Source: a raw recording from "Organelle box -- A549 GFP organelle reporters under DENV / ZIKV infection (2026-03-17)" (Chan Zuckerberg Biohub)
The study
Live A549 human lung adenocarcinoma cells, each well carrying one GFP-tagged organelle marker, were imaged in 3D every 6 h on a spinning-disk confocal, uninfected (two wells) or exposed to Dengue or Zika virus.

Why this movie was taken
It is one of 9 fields from the Dengue well C4 with this marker, in a systematic collection; 17 uninfected fields (wells A4, B4) share its marker, layout, timing and contrast. It was not chosen for what it shows. Left: GFP-tagged SLC3A2, a plasma membrane marker, as a maximum projection that may not span the full cell depth (gamma 0.7; brightest parts can saturate). Right: label-free phase, one plane. Both panels show the same field, 0.353 µm per pixel in the data; fluorescence is reduced in size. Five frames, at 0, 6, 12, 18 and 24 h after the first; filming began a few hours after virus was added, dose not given. No channel reports which cells are infected. Cells can move, divide or detach unseen between frames. Bleaching, drift and focus are uncorrected. Fields of one well may overlap and are not independent replicates.

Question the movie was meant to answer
Do the SLC3A2 signal, cell shape, cell number or phase appearance change over 24 h in the virus-exposed well, and does any change differ from uninfected fields?

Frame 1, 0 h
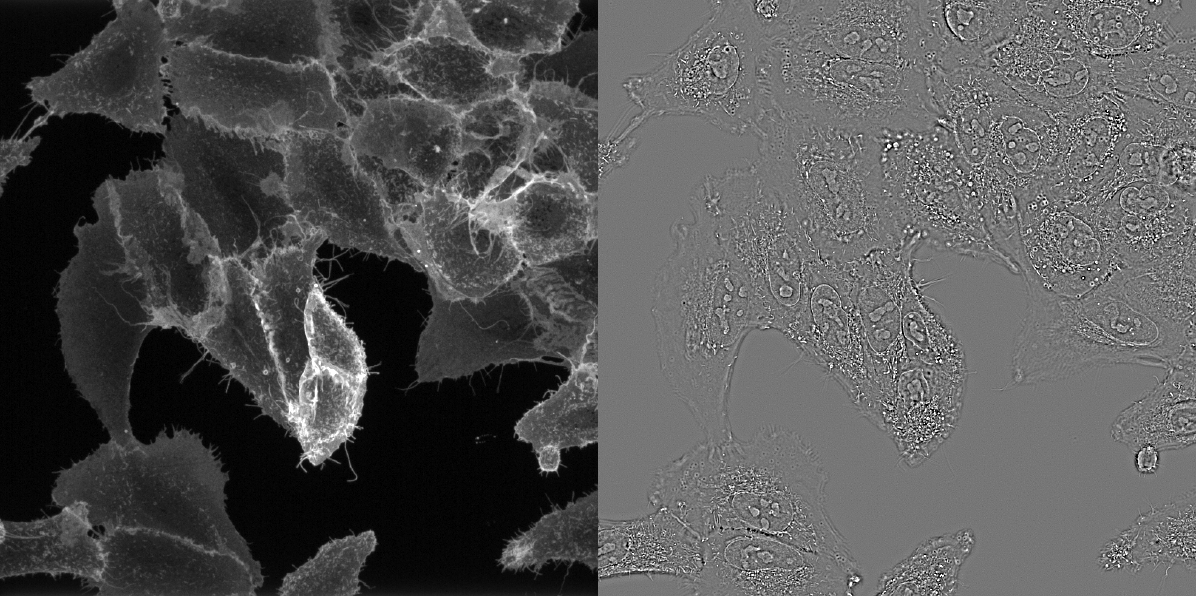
These A549 lung epithelial cells carry GFP on SLC3A2 (CD98 heavy chain), a single-pass glycoprotein that brings amino acid transporters such as LAT1 to the cell surface and, in other work, also supports integrin signalling. The tag therefore outlines plasma membrane and can also mark endosomes or newly made protein in transit. Dengue virus is known to enter by endocytosis, replicate on remodelled ER membranes and leave through the secretory pathway, so the experiment asks whether infection alters this surface protein, cell shape or survival.

A few hours after exposure, the population looks adherent and largely healthy. Most cells are well spread, with intact oval nuclei, prominent nucleoli and granular cytoplasm in phase. They form a loose, incomplete sheet in which SLC3A2 is strongest along contacts, where membranes overlap or stand upright, and it continues into filopodia or retraction fibres along free edges. Small ring-like structures in a few cells are probably vesicles or macropinosomes. Two adjoining cells at a free margin are much brighter, perhaps sisters with high expression or thicker cells projecting more membrane. A small rounded body beside one cell may be a dying cell or fragment. Nothing here identifies infected cells, so this is the starting point rather than evidence of a viral effect.

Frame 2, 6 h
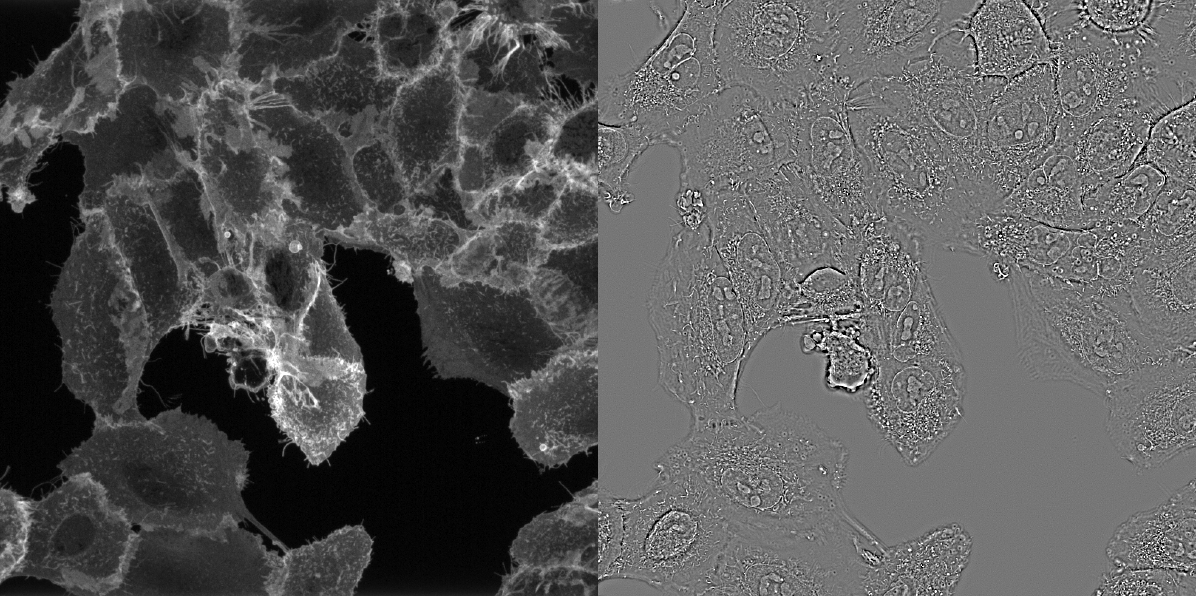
One cell at the free margin, beside the bright pair, has contracted sharply and may have begun to die while its neighbours keep spreading. Where flat cytoplasm reached the edge at 0 h, there is now a compact, refractile, blebbed body in phase, with SLC3A2 outlining hollow membrane blebs and a tangle of fibres still attached to neighbours. A second, smooth rounded cell just above it is linked by the same fibres. Apoptotic contraction and blebbing would leave such a remnant, but a blebbing or failed division, or a non-lethal collapse, remains possible from one time point. A single such cell cannot be assigned to Dengue, since isolated deaths also occur in uninfected cultures.

The rest of the sheet is active: cells have moved into the upper-left gap, bare substrate falls from about 32% to 24% of the field, and a rounded cell at the upper right with radiating retraction fibres is probably entering mitosis. The bright pair has dimmed while the rest of the field has not. The lower cell now covers roughly half as much area again, which fits flattening; the upper one dims more without comparable spreading, so lost height, a changed overlap or membrane turnover could be responsible. Short SLC3A2 streaks, probably microvilli or ridges, now stand out on previously smooth flat cells. SLC3A2 remains at the surface overall.

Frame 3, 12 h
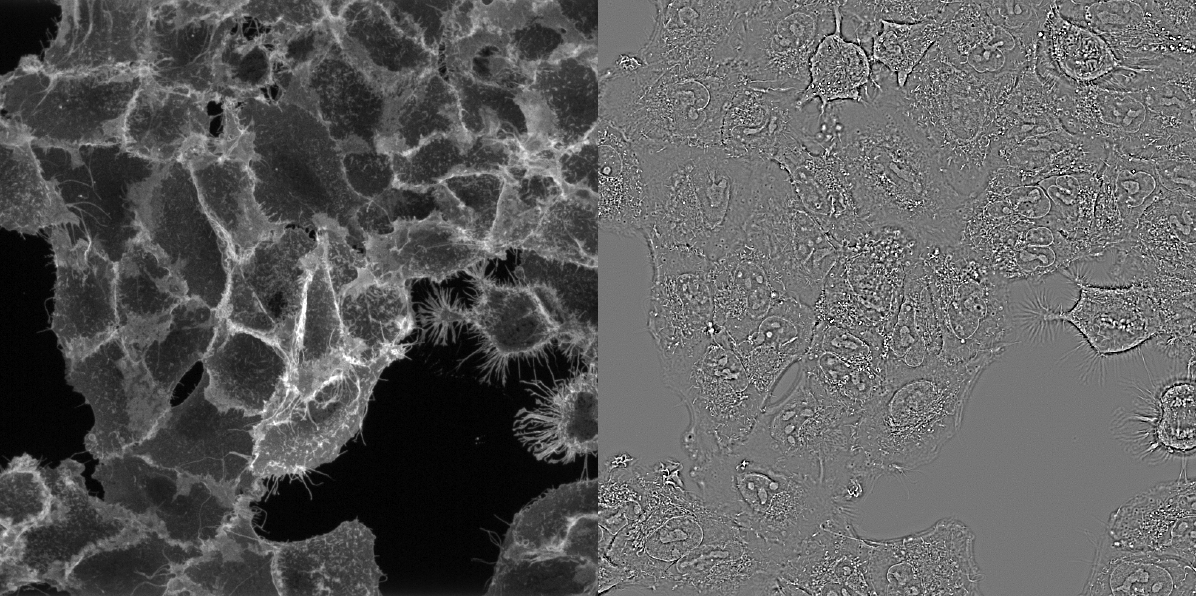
Migration and spreading have closed the notch in the sheet, leaving about 17% of the field bare. Where the blebbed body sat there are now flat, nucleated cells joined by SLC3A2-rich contacts, and the upper sheet has met the lower group. The body itself is gone. It may have detached, but it could also have divided or re-spread, so the earlier reading of death is less secure.

At the right margin, two cells that had been broadly spread are probably dividing. One is compact and has no clear nuclear outline; a single irregular bar across its middle fits chromosomes gathered near a metaphase plate. Fans of SLC3A2-coated retraction fibres remain where its edge had been attached. Below it, a rounded cell holds two parallel bars, one toward each end, with a slight indentation of its side between them, which fits anaphase or early cytokinesis. Both keep their long retraction fibres, which in other mammalian cells mark the old adhesive footprint and guide re-spreading. Near the upper margin three more cells have contracted, with small fibre-spanned gaps beside them; they could be approaching mitosis, re-spreading or simply retracting.

SLC3A2 stays at the surface, concentrated at contacts and short ridges. The sheet shows no general collapse, and nothing here points specifically to Dengue.

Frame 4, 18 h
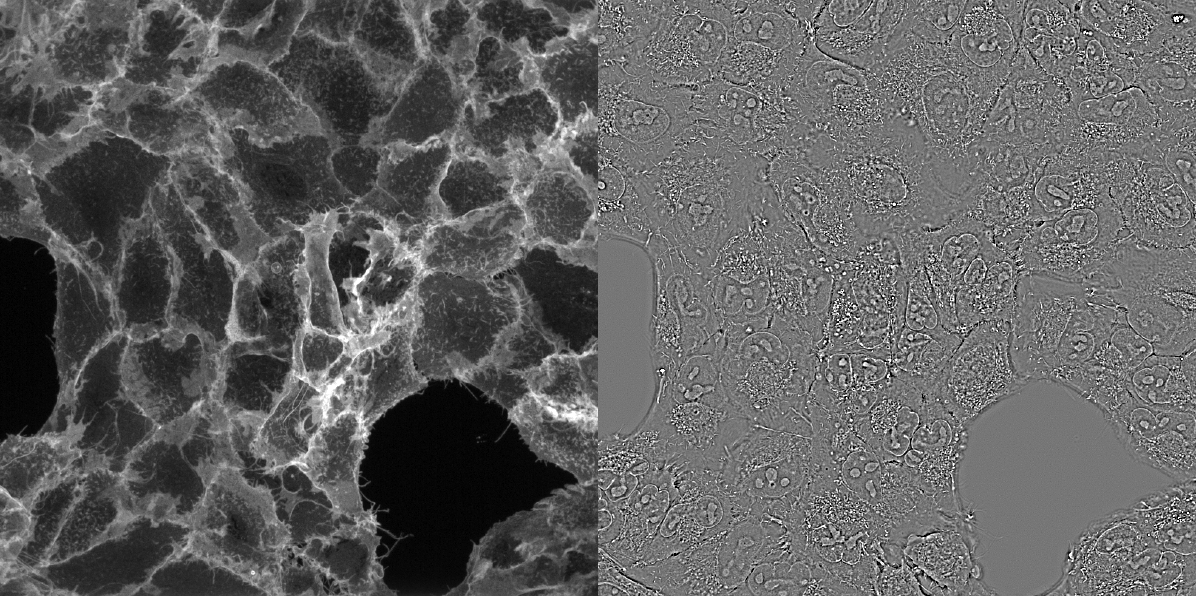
The sheet keeps closing over free substrate, with only about 10% of the field still bare. On the right, where the two probably mitotic cells stood, several flat nucleated cells now join the central group through continuous SLC3A2-rich contacts, and the fans of retraction fibres are gone. There are more nuclei here than the two cells of 6 h earlier, which fits both divisions finishing and the daughters re-spreading along the old adhesion tracks, although neighbours could have moved in and cell identity cannot be followed across 6 h. It argues against the rounding having been the start of death. The contracted cells near the upper margin have also given way to flat, joined cells.

The right-hand gap is now bounded by a smoothly curved margin, which suggests tension along the edge, perhaps from an actin cable. The left-hand gap has shrunk by about a third as the remaining cleft between the upper and lower groups closed. In the crowded centre, SLC3A2 is brightest in folded, overlapping borders; adjacent dark patches contain cells in phase, so they are probably weakly labelled cells.

SLC3A2 otherwise remains at contacts and short surface ridges, with no widespread rounding or loss. Any Dengue effect is still not apparent.

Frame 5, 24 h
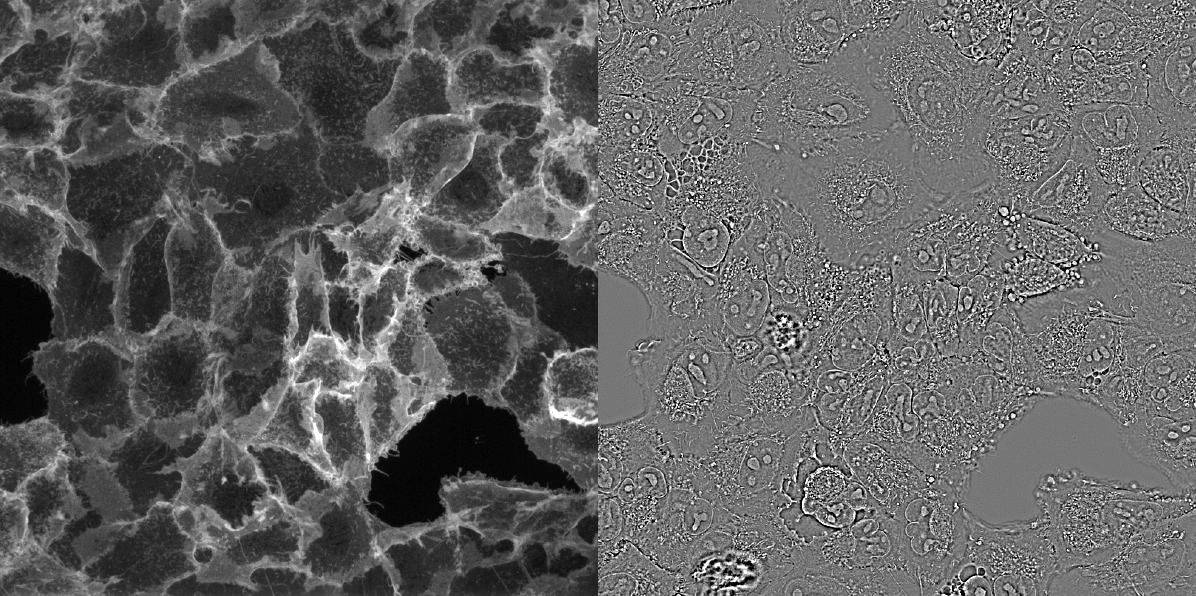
Some cells now show signs of stress while the sheet keeps closing. Right of centre, two neighbouring cells carry rows of SLC3A2-outlined blebs along their edges, beaded in phase too, and small holes spanned by fibres have opened or widened beside them. Blebs like these form where contractile cortex lets go of the membrane, so these cells are probably retracting. That could be early apoptosis, but blebbing can be reversible, and the cell bordering the right-hand gap also has a beaded edge while staying spread.

Phase also shows a blebbed cell at the upper margin, a honeycomb of vacuole- or bleb-like bodies at upper left, rounder vacuoles beside a nucleus at the lower margin, and two dense refractile bodies without matching SLC3A2 signal. These dense bodies are probably dead cells or debris above the projected depth. In the lower centre a compact, refractile body sits inside a lacy border, perhaps a cell drawn in from its old footprint, but SLC3A2 shows only a dark patch within a spread outline there, so its rounding is uncertain.

Elsewhere, cells have roughly halved the right-hand gap, mainly from below, and SLC3A2 remains at contacts and microvillus-like ridges. Late Dengue damage is plausible, but crowding or ordinary turnover could explain this: an uninfected field at the same time also holds cells ringed by SLC3A2-outlined blebs.

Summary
SLC3A2 (CD98 heavy chain) brings amino acid transporters to the cell surface and, in other work, supports integrin signalling [PMC10562705]; here its GFP tag outlines the membrane of A549 cells as they build a sheet. At 0 h the cells formed a loose, incomplete layer with about 32% of the field bare. By 6 h one cell at the margin had become a blebbed body, while neighbours kept spreading. By 12 h flat cells occupied its place, and two cells on the right were probably dividing, one near metaphase and one in anaphase or early cytokinesis, with SLC3A2-coated retraction fibres around them. By 18 h flat, joined cells with more nuclei filled that area, consistent with division and re-spreading, and the remaining right-hand gap had a smooth margin. By 24 h only about 5% was bare. Migration, spreading and probably proliferation filled the space. At 24 h two neighbouring cells blebbed beside small holes, and vacuoles and dense refractile bodies appeared, so local stress or death accompanied continued closure.

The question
Partly. Within this field, SLC3A2 stays at the surface throughout and its contact network becomes more continuous as cells crowd; the typical (median) signal over cells rises about a fifth from 0 to 24 h. A rough count gives about 30 nuclei at 0 h and about 65 at 24 h, though cells may have migrated in. Shape changes are mostly spreading, crowding and transient, probably mitotic, rounding. Phase shows blebbing, vacuole-like bodies and dense debris mainly at 24 h.

Most of this also occurs without virus. Four uninfected fields close their gaps too (39-57% bare at first, 0.3-24% at 24 h), their median SLC3A2 signal rises by about 12-58%, and they contain rounded cells with retraction fibres, debris and, in one field at 24 h, SLC3A2-outlined blebbing. Bright bead-like structures in phase at 24 h are densest in this field, 1.5 to 3.7 times the four controls, but a second field of the Dengue well barely exceeds the highest control, and such beads include ordinary granules as well as blebs. So closure, SLC3A2 signal and cell shape show no clear Dengue effect; extra late blebbing or granularity is possible but not established from one infected well with infected cells unidentified. In other work, A549 cultures fully infected with Dengue-2 looked no different from mock at 28 h [PMC3966871], so little visible change need not mean little infection.

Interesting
1. The two blebbing neighbours at 24 h could be infected sisters, share a local stress, or be reacting to tension beside the holes. Similar blebbing in an uninfected field weakens a specific viral cause. I have high confidence in the blebbing, low in its cause. Viral antigen staining, a caspase reporter and imaging every few minutes would separate these.

2. Short SLC3A2-rich streaks appear between 0 and 6 h on flat cells that had been smooth, and persist. One uninfected field shows a similar field-wide rise over the first 18 h and the others are already streaked at 0 h, so they are probably microvilli or ridges linked to culture conditions or density rather than Dengue. Confidence is moderate. Full-depth stacks with ezrin and actin labelling would test this.

3. The honeycomb in phase at 24 h, upper left, could be swollen endosomes, macropinosomes, dilated ER or clustered blebs; SLC3A2 shows no clear matching rings, and none of the four uninfected fields has a comparable one at 24 h. The related Zika virus causes ER-derived vacuolation in muscle cells [PMC7508361], but one cell cannot show that Dengue does so here. I am fairly sure of the structure, not of its identity. Dextran uptake with LAMP1, ER and viral antigen labelling could identify it and test a link to infection.

